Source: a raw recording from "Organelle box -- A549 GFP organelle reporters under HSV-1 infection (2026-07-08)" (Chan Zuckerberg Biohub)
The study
Live human lung adenocarcinoma cells (A549), each well carrying one GFP-tagged organelle marker, are left uninfected or given mCherry-tagged herpes simplex virus 1 (HSV-1) at MOI 3 and imaged on a spinning-disk confocal every 3 h. The collection pairs organelle reporters with label-free phase, a DNA stain and a virus signal.

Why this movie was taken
It is one of 32 infected fields (wells B1, C1) with this marker; 18 uninfected fields (wells A1, D1) are the controls. It was not chosen for what it shows. This is well C1, with virus added. Top left: GFP-SEC61B, an endoplasmic reticulum marker, as a maximum projection that may not span the whole cell depth. Top right: phase reconstructed from brightfield, one plane. Bottom left: the virus's mCherry, a marker of infected cells, one plane. Bottom right: Hoechst (DNA), one plane. There are 7 frames, at 0, 3, 6, 9, 12, 15 and 18 h after virus addition; 0.351 µm per pixel. Fluorescence has gamma 0.7 and fixed contrast; bright parts can saturate. Bleaching, drift and focus are uncorrected. Cells can move, divide or detach unseen between frames.

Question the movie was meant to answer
Do the ER marker, cell shape, DNA stain and viral mCherry change over 18 h after virus addition, and if so when and in which cells?

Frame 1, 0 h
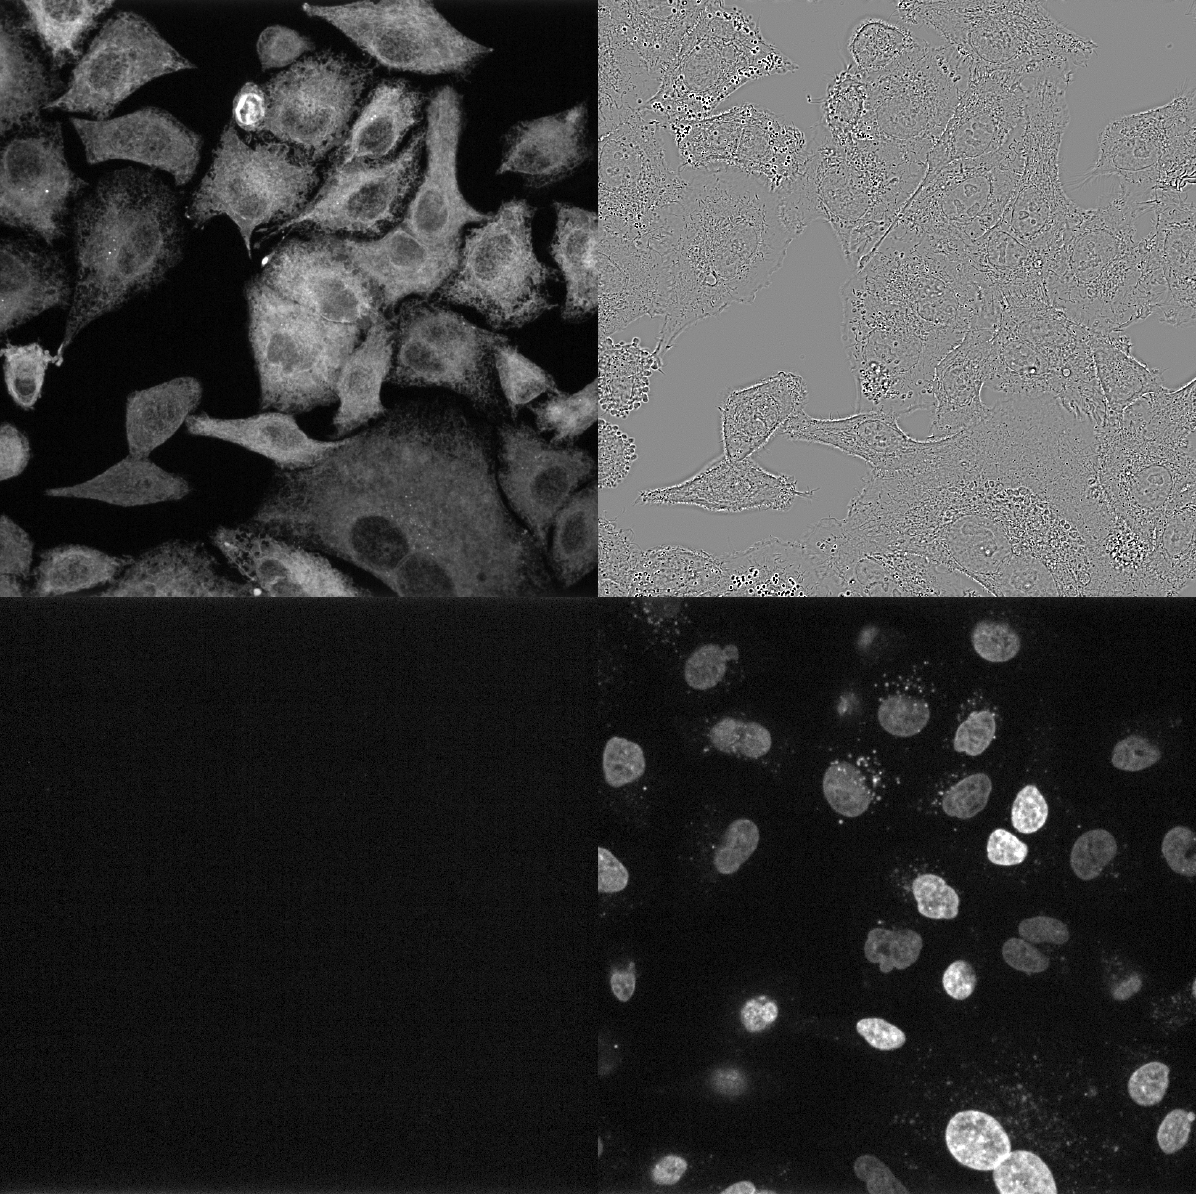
These A549 cells, a lung epithelial cancer line, are still in their baseline state: spread, with intact nuclei and no detectable viral mCherry. SEC61B belongs to the translocon, the channel through which new secretory and membrane proteins enter the ER, so its GFP tag marks ER membrane. That ER fills the cytoplasm, dense around the nuclei and lacier toward the thin cell margins, and it continues into the outer nuclear membrane, seen as faint rims around dark nuclei.

HSV-1 is known to deliver its genome into the nucleus, replicate there and displace host chromatin. Its glycoproteins are made at the ER, and its capsids leave through the nuclear envelope, so infection should strain both compartments marked here. The missing mCherry fits a virus that has not yet expressed its reporter; it cannot show which cells have taken up particles.

The population is uneven before any viral effect. Reporter level varies between cells, some nuclei are lobed, and one very large, flat cell holds two big nuclei, probably polyploid after failed division. Hoechst puncta beside several nuclei are probably dye in lysosomes, though other cytoplasmic DNA is possible. One small, compact, very GFP-bright body is probably a dying cell or remnant, so not every later death need be viral.

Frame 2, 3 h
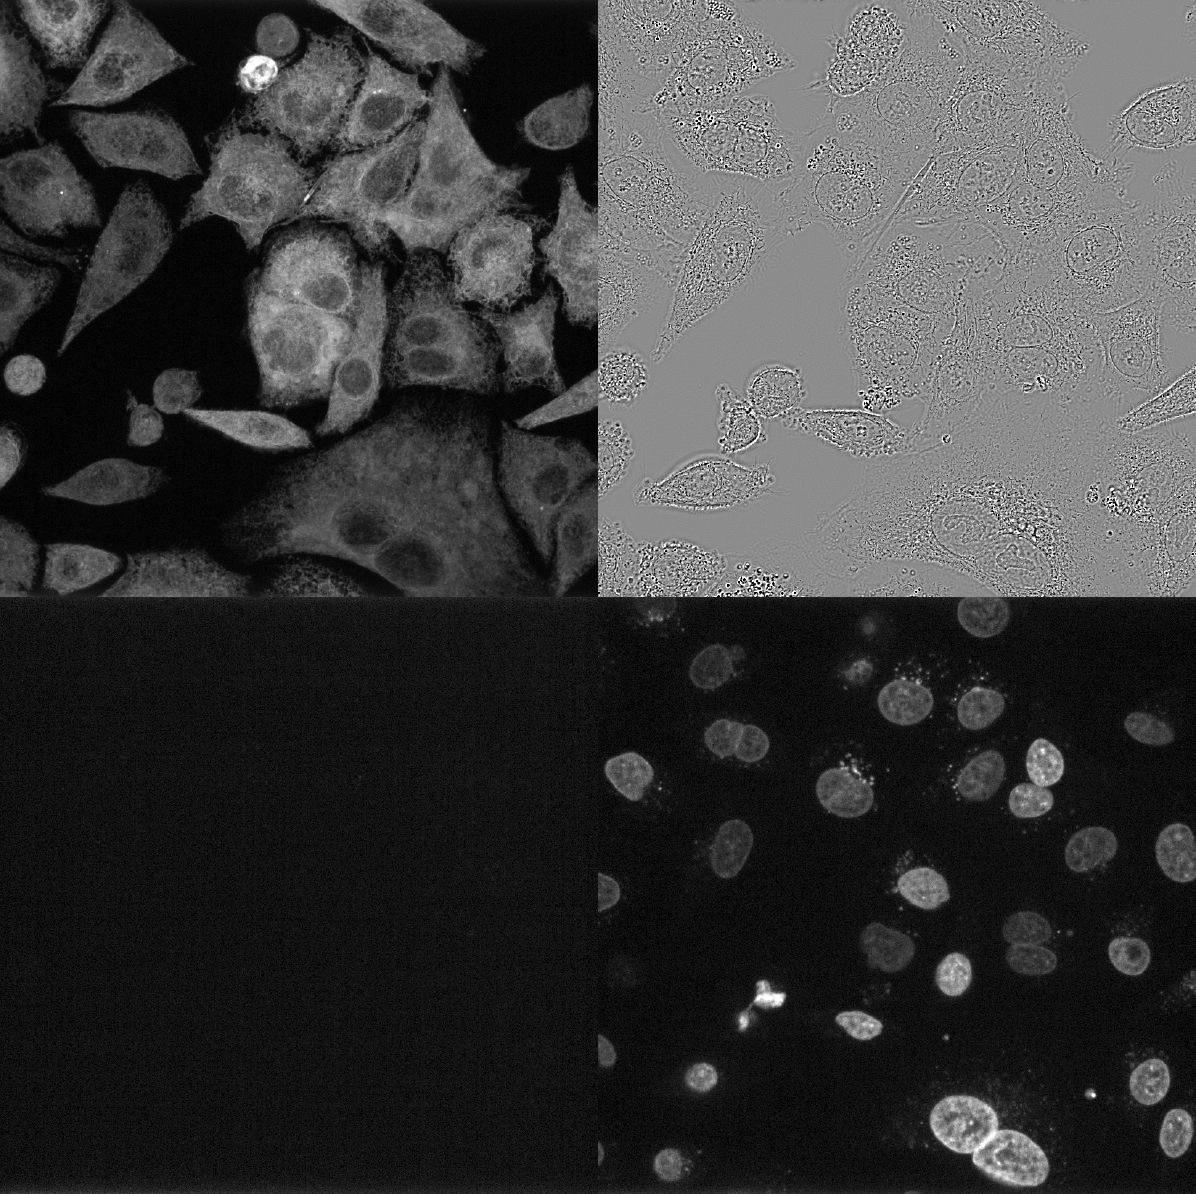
The infection, if established, is still silent at the reporter: viral mCherry remains undetectable at 3 h. HSV-1 early genes are usually active by now in other cells, so this does not rule out infection.

Several cells have pulled in their margins. A broad cell beside the open area is now a narrow wedge, and a small spread cell at the field edge has rounded up. Actomyosin contraction and loss of adhesion, whether virus-triggered or ordinary migration and handling, would both fit. Their ER remains continuous around the nuclei, with no sign of fragmentation.

One formerly spread cell is now two unequal rounded bodies holding bright, compacted DNA joined by a thin strand. This is probably a faulty late mitosis with a chromatin bridge, though apoptosis is possible.

Many nuclei show clearer DNA rims, most strikingly in the giant cell. That could be early chromatin margination, but a focus shift could also sharpen edges. One nucleus called lobed now looks like two touching nuclei.

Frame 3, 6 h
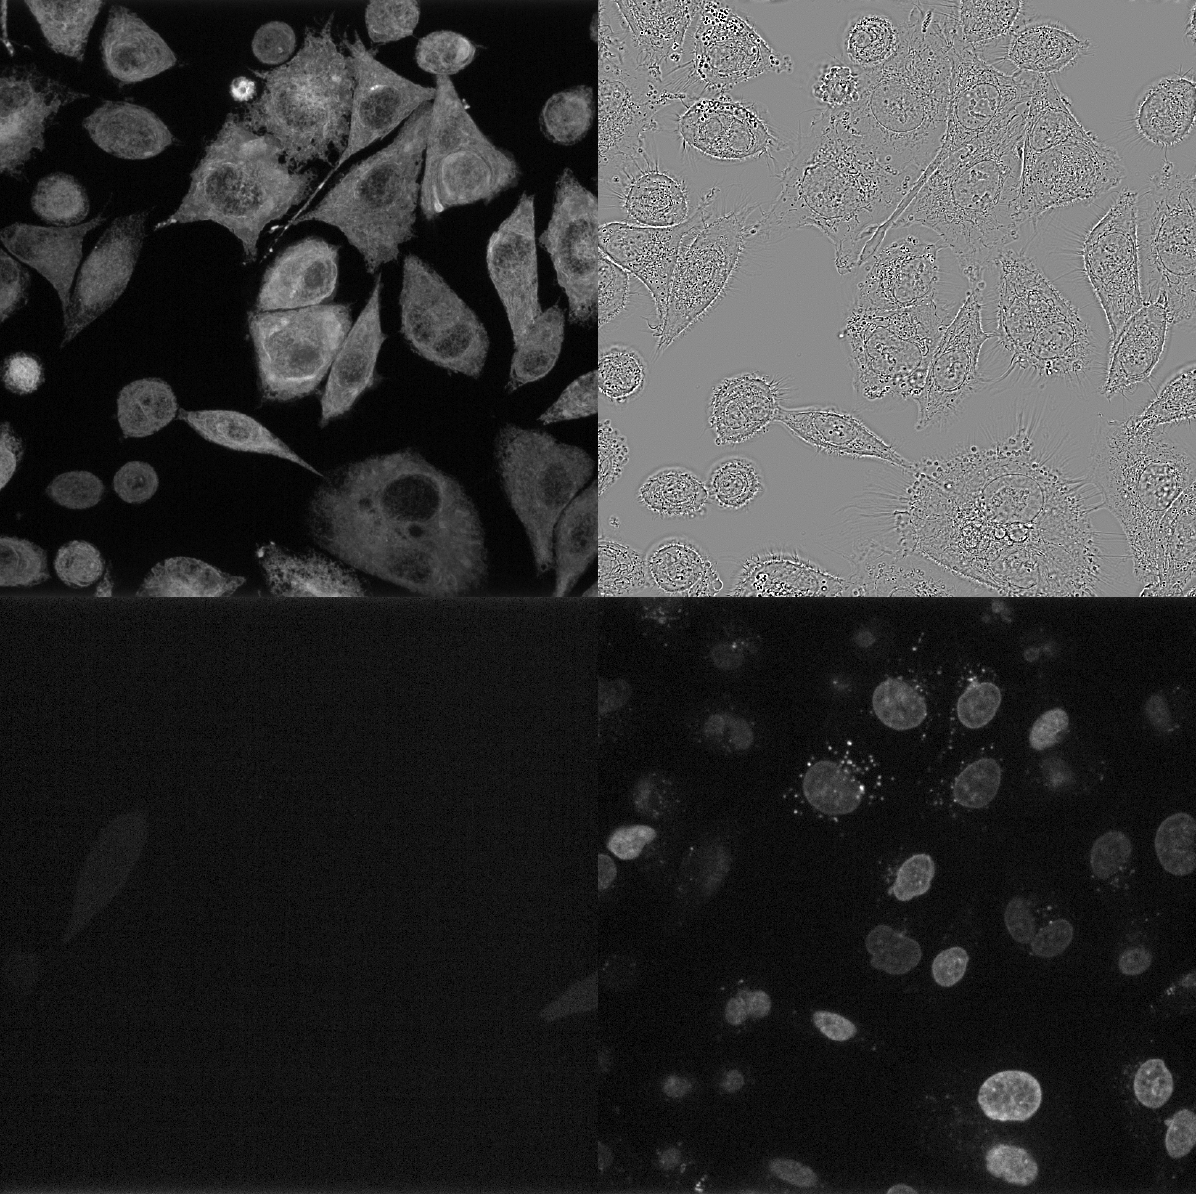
Viral gene expression has become detectable in a few cells: faint mCherry fills a tapered cell at the left, a neighbouring small rounded cell and a spindle-shaped cell at the right margin. Staggered genome delivery or activation could explain why only some have crossed detection.

Contraction is far more widespread. Cells now cover about 50% of the field, down from 64% at 3 h. The giant cell has lost more than half its area, leaving retraction fibres where adhesions still hold, and neighbours have separated. Most contracted cells lack visible mCherry, yet cells in uninfected fields stay spread and gain cover over the same hours. A response to the inoculum, probably infection still below reporter detection, is therefore more likely than ordinary culture drift.

The ER has thickened into curved bands around several nuclei, probably sheets packed together as cytoplasm contracts. Round ER-free spaces beside the giant cell's nuclei are probably vacuoles.

The bridged pair now appears as one rounded cell with a two-lobed nucleus and decondensed DNA, favouring failed cytokinesis over apoptosis. A nearby spindle cell has probably divided into two. The giant cell's softer DNA rims weaken the earlier margination idea; many other nuclei blur as rounding shifts them out of the plane.

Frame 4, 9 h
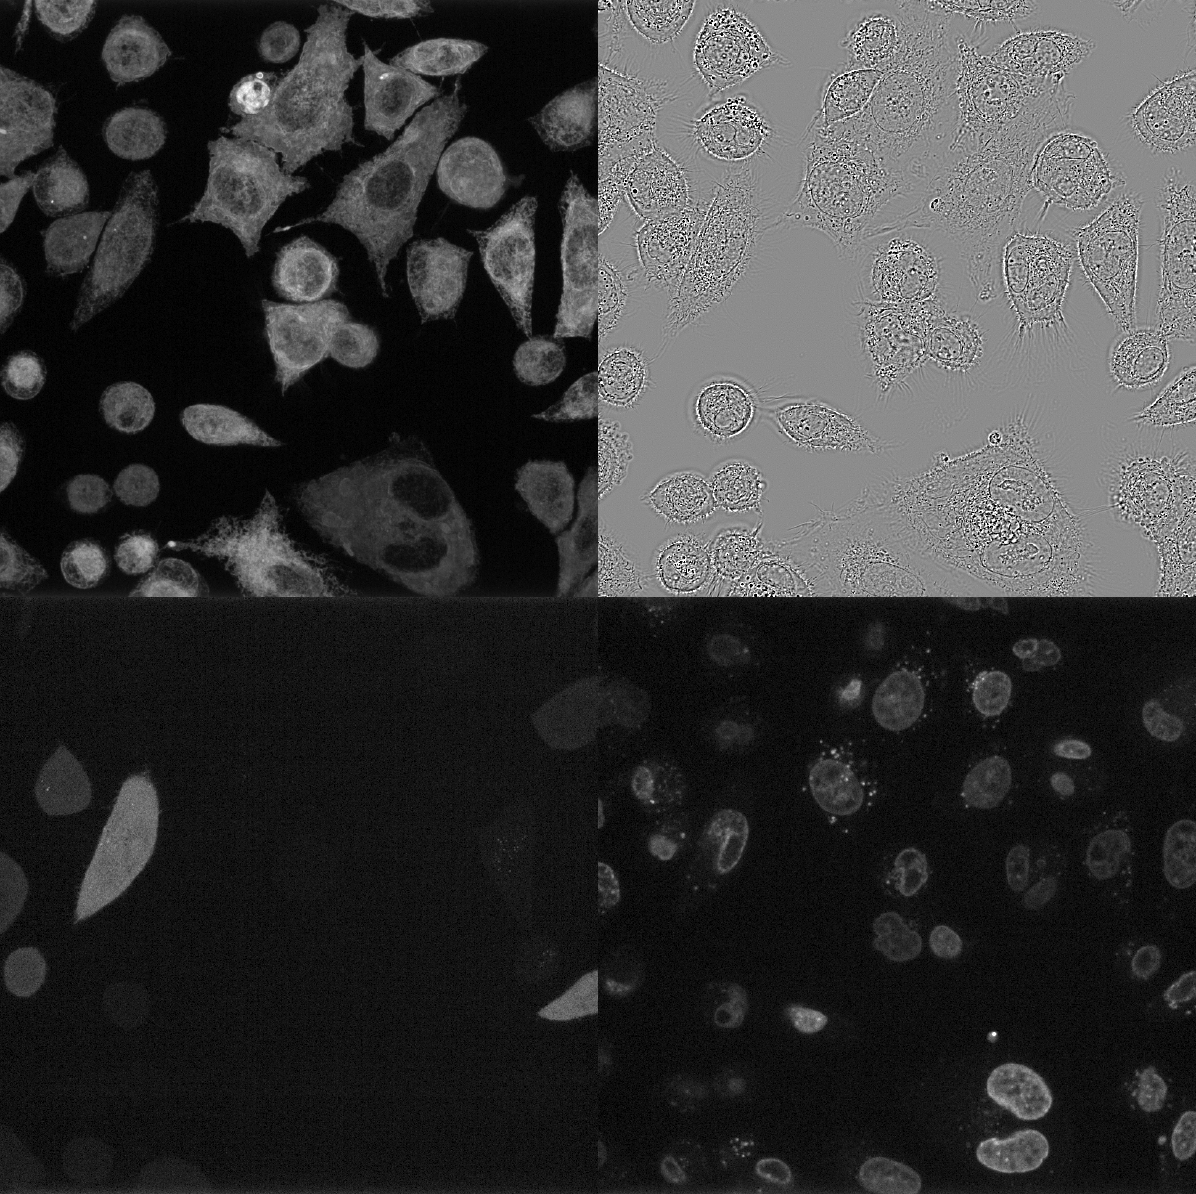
Viral gene expression has risen steeply and reached more cells. The tapered cell, its small rounded neighbour and the right-margin cell now shine with mCherry, and several others have crossed detection, including a right-hand spindle cell and a small round cell below it, both faint but already holding brighter puncta.

In several mCherry-positive cells the nucleus is being reorganised: Hoechst forms a rim or crescent around a DNA-poor interior, with an internal strand in the tapered cell. Viral replication compartments pushing host chromatin outward would explain this, as in other HSV-1 infections [PMC6832731]. A faintly positive rounded cell has a matching hole in its DNA and SEC61B signal. A central cell has a similar rim while its mCherry is only just above background, so nuclear remodelling can be well advanced when reporter is scarcely detectable; this does not show that it comes first.

Rounding continues, wrapping ER around nuclei, but does not track mCherry: the brightest tapered cell stays elongated, while many rounded cells are dark. The giant cell remains negative and has changed shape more than it has shrunk.

The compact GFP-bright body I called dying is now larger, vacuolated and nucleated, so it is probably a stressed cell.

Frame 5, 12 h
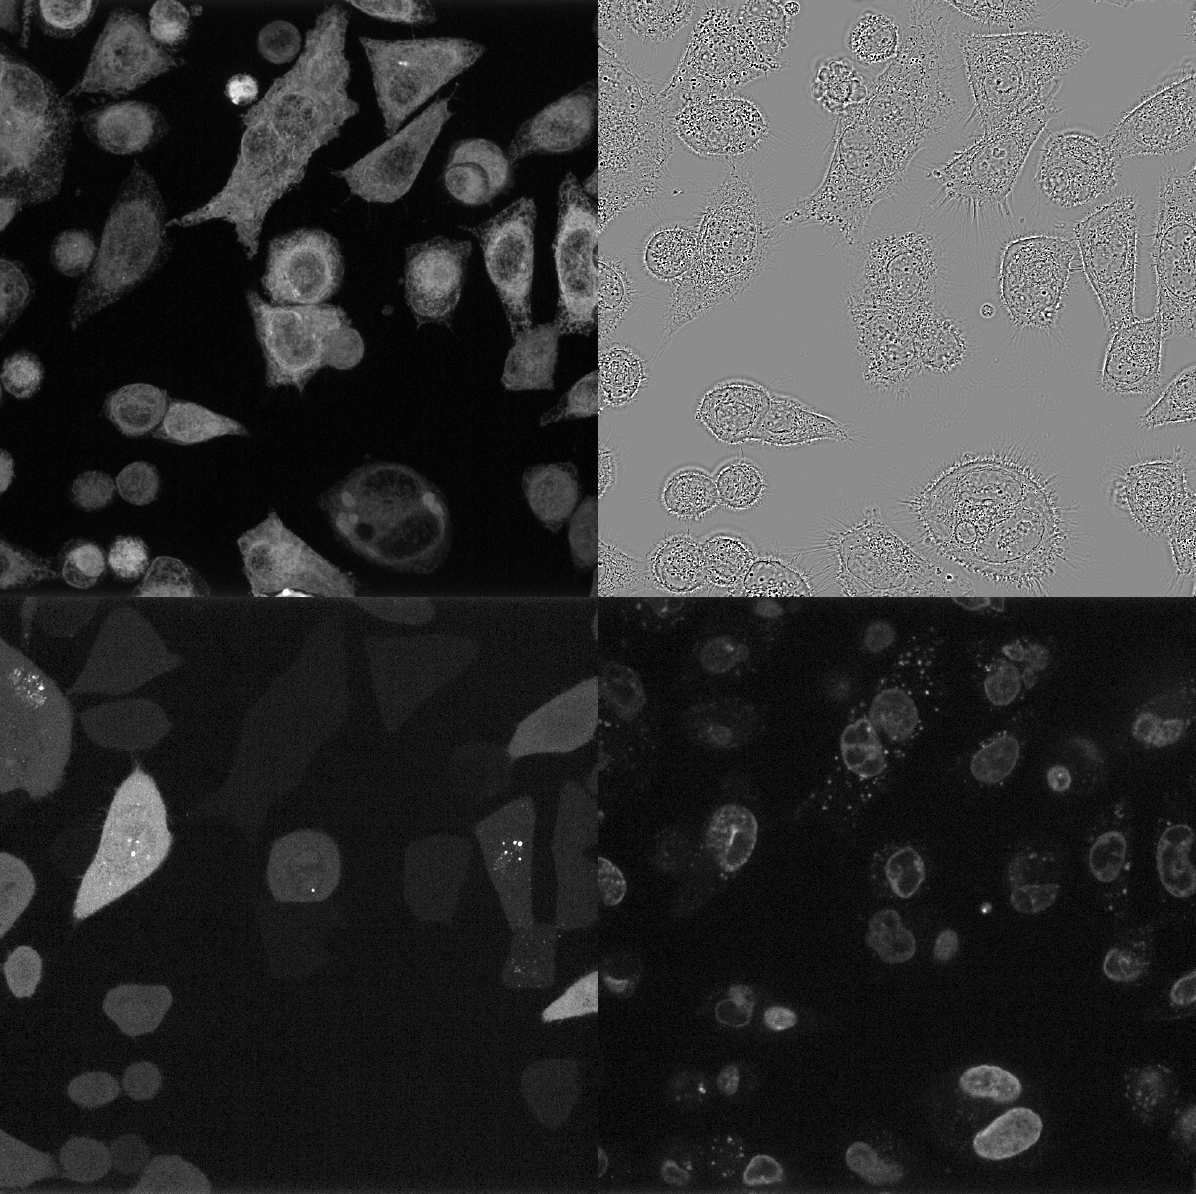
Most cells now express the viral reporter: mCherry-positive cells make up about three quarters of the cell area, against a fifth at 9 h, probably as late starters cross detection. In other HSV-1 cultures onset differs between cells by more than 3 h [PMC5671993]. The central cell, barely positive at 9 h, is now clearly so, with its DNA rim kept. Bright mCherry puncta in the tapered cell, a right-hand spindle cell and a large left-edge cell could be viral protein in assembly sites or in endosomes or lysosomes.

Some neighbours may be fusing, as viral glycoproteins can drive in other HSV-1 infections. Two upper cells now share a continuous SEC61B outline with adjacent nuclei and even, faint mCherry; an upper triangular cell and the spindle cell that lay against it look similarly merged. Overlap could mimic this. The right-hand spindle cell and its smaller neighbour touch but still differ in SEC61B and mCherry.

Nearby, SEC61B outlines a round cell apparently sitting inside a larger rounded one, possibly cell engulfment.

The giant cell has rounded inside a fringe of retraction fibres, its ER gathering into compact bodies, probably condensed membrane. It remains mCherry-negative with DNA-filled nuclei, although a similarly large cell in an uninfected field stays flat.

The GFP-bright cell has shrunk and blebbed again, as at 6 h before it re-spread, so its fate is open.

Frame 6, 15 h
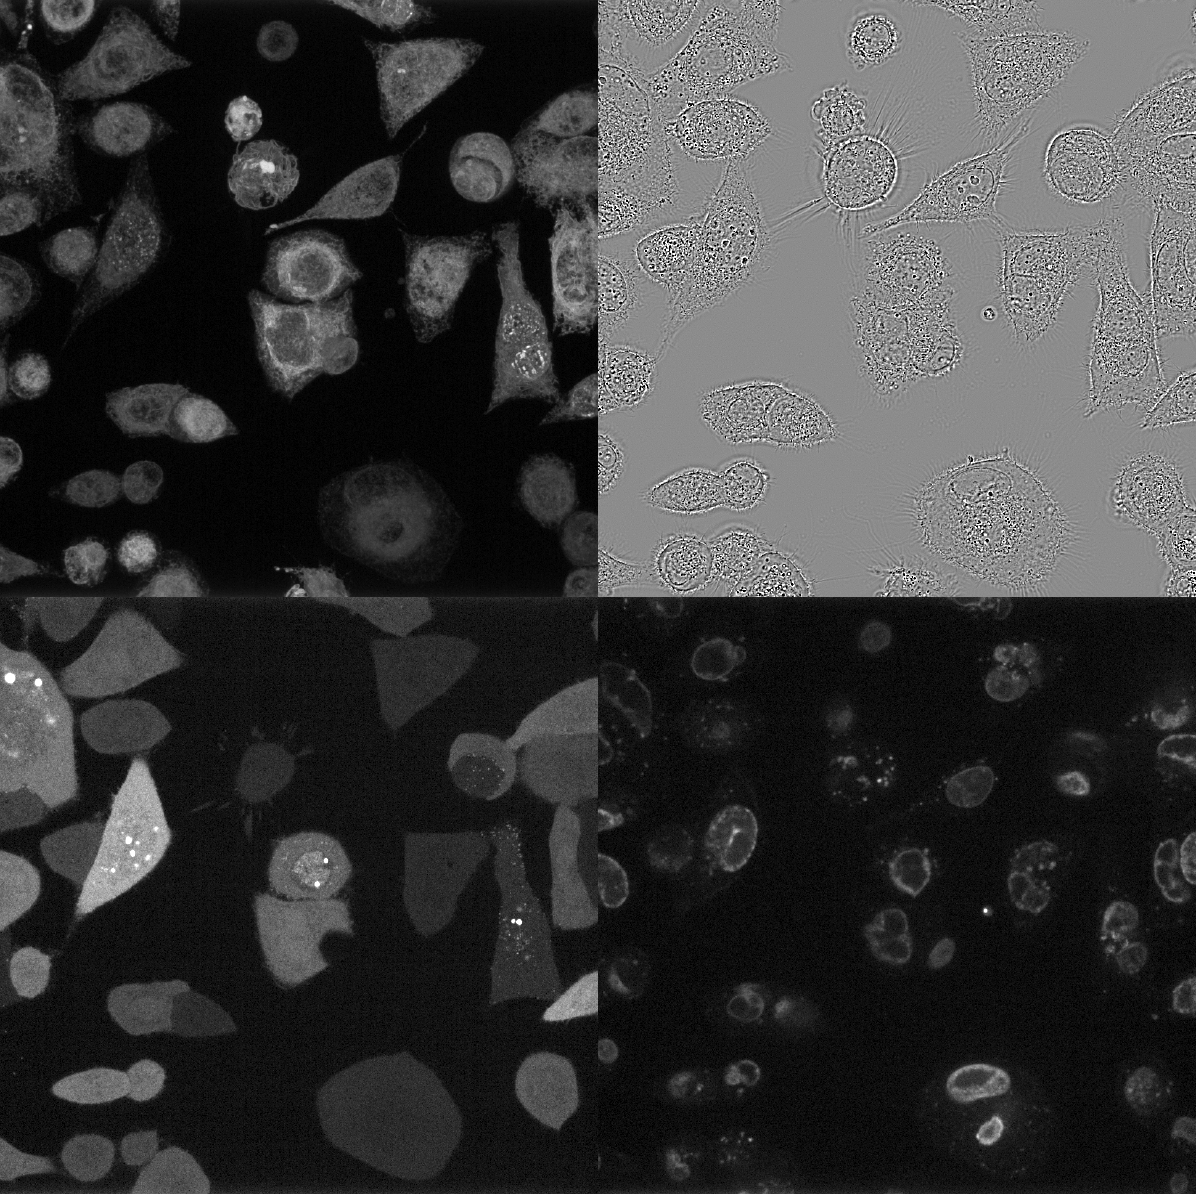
Viral expression is now detectable in the giant cell: even mCherry fills it, and its DNA appears in bright nuclear rims, one nucleus looking much smaller. It has also flattened again, so its earlier rounding was not a one-way death process. The lower partner of the central cell has gone from nearly dark to strongly positive, while that central cell now concentrates granular mCherry in its nucleus, probably viral protein at replication or assembly sites.

The right-hand spindle cell and its smaller neighbour, separate at 12 h, now form one elongated body with two nuclei and even cytoplasmic mCherry and SEC61B, strengthening the case for fusion. Elsewhere a pair within one outline keeps a sharp mCherry boundary, so contact alone has not mixed their contents.

A new ER change appears: SEC61B forms clusters of bright bodies over both nuclei of the fused body, and finer ones over the tapered cell's nucleus. These could be ER or nuclear membrane folded against or into the nucleus; the projection cannot separate above from inside.

The upper two-nucleus body has collapsed into a sphere, leaving mCherry-containing retraction fibres. Its ER has clumped around round voids, probably vacuoles, and only irregular Hoechst fragments remain in this plane; its nuclei may lie outside it. A nearby spindle cell and a small rounded cell remain mCherry-negative.

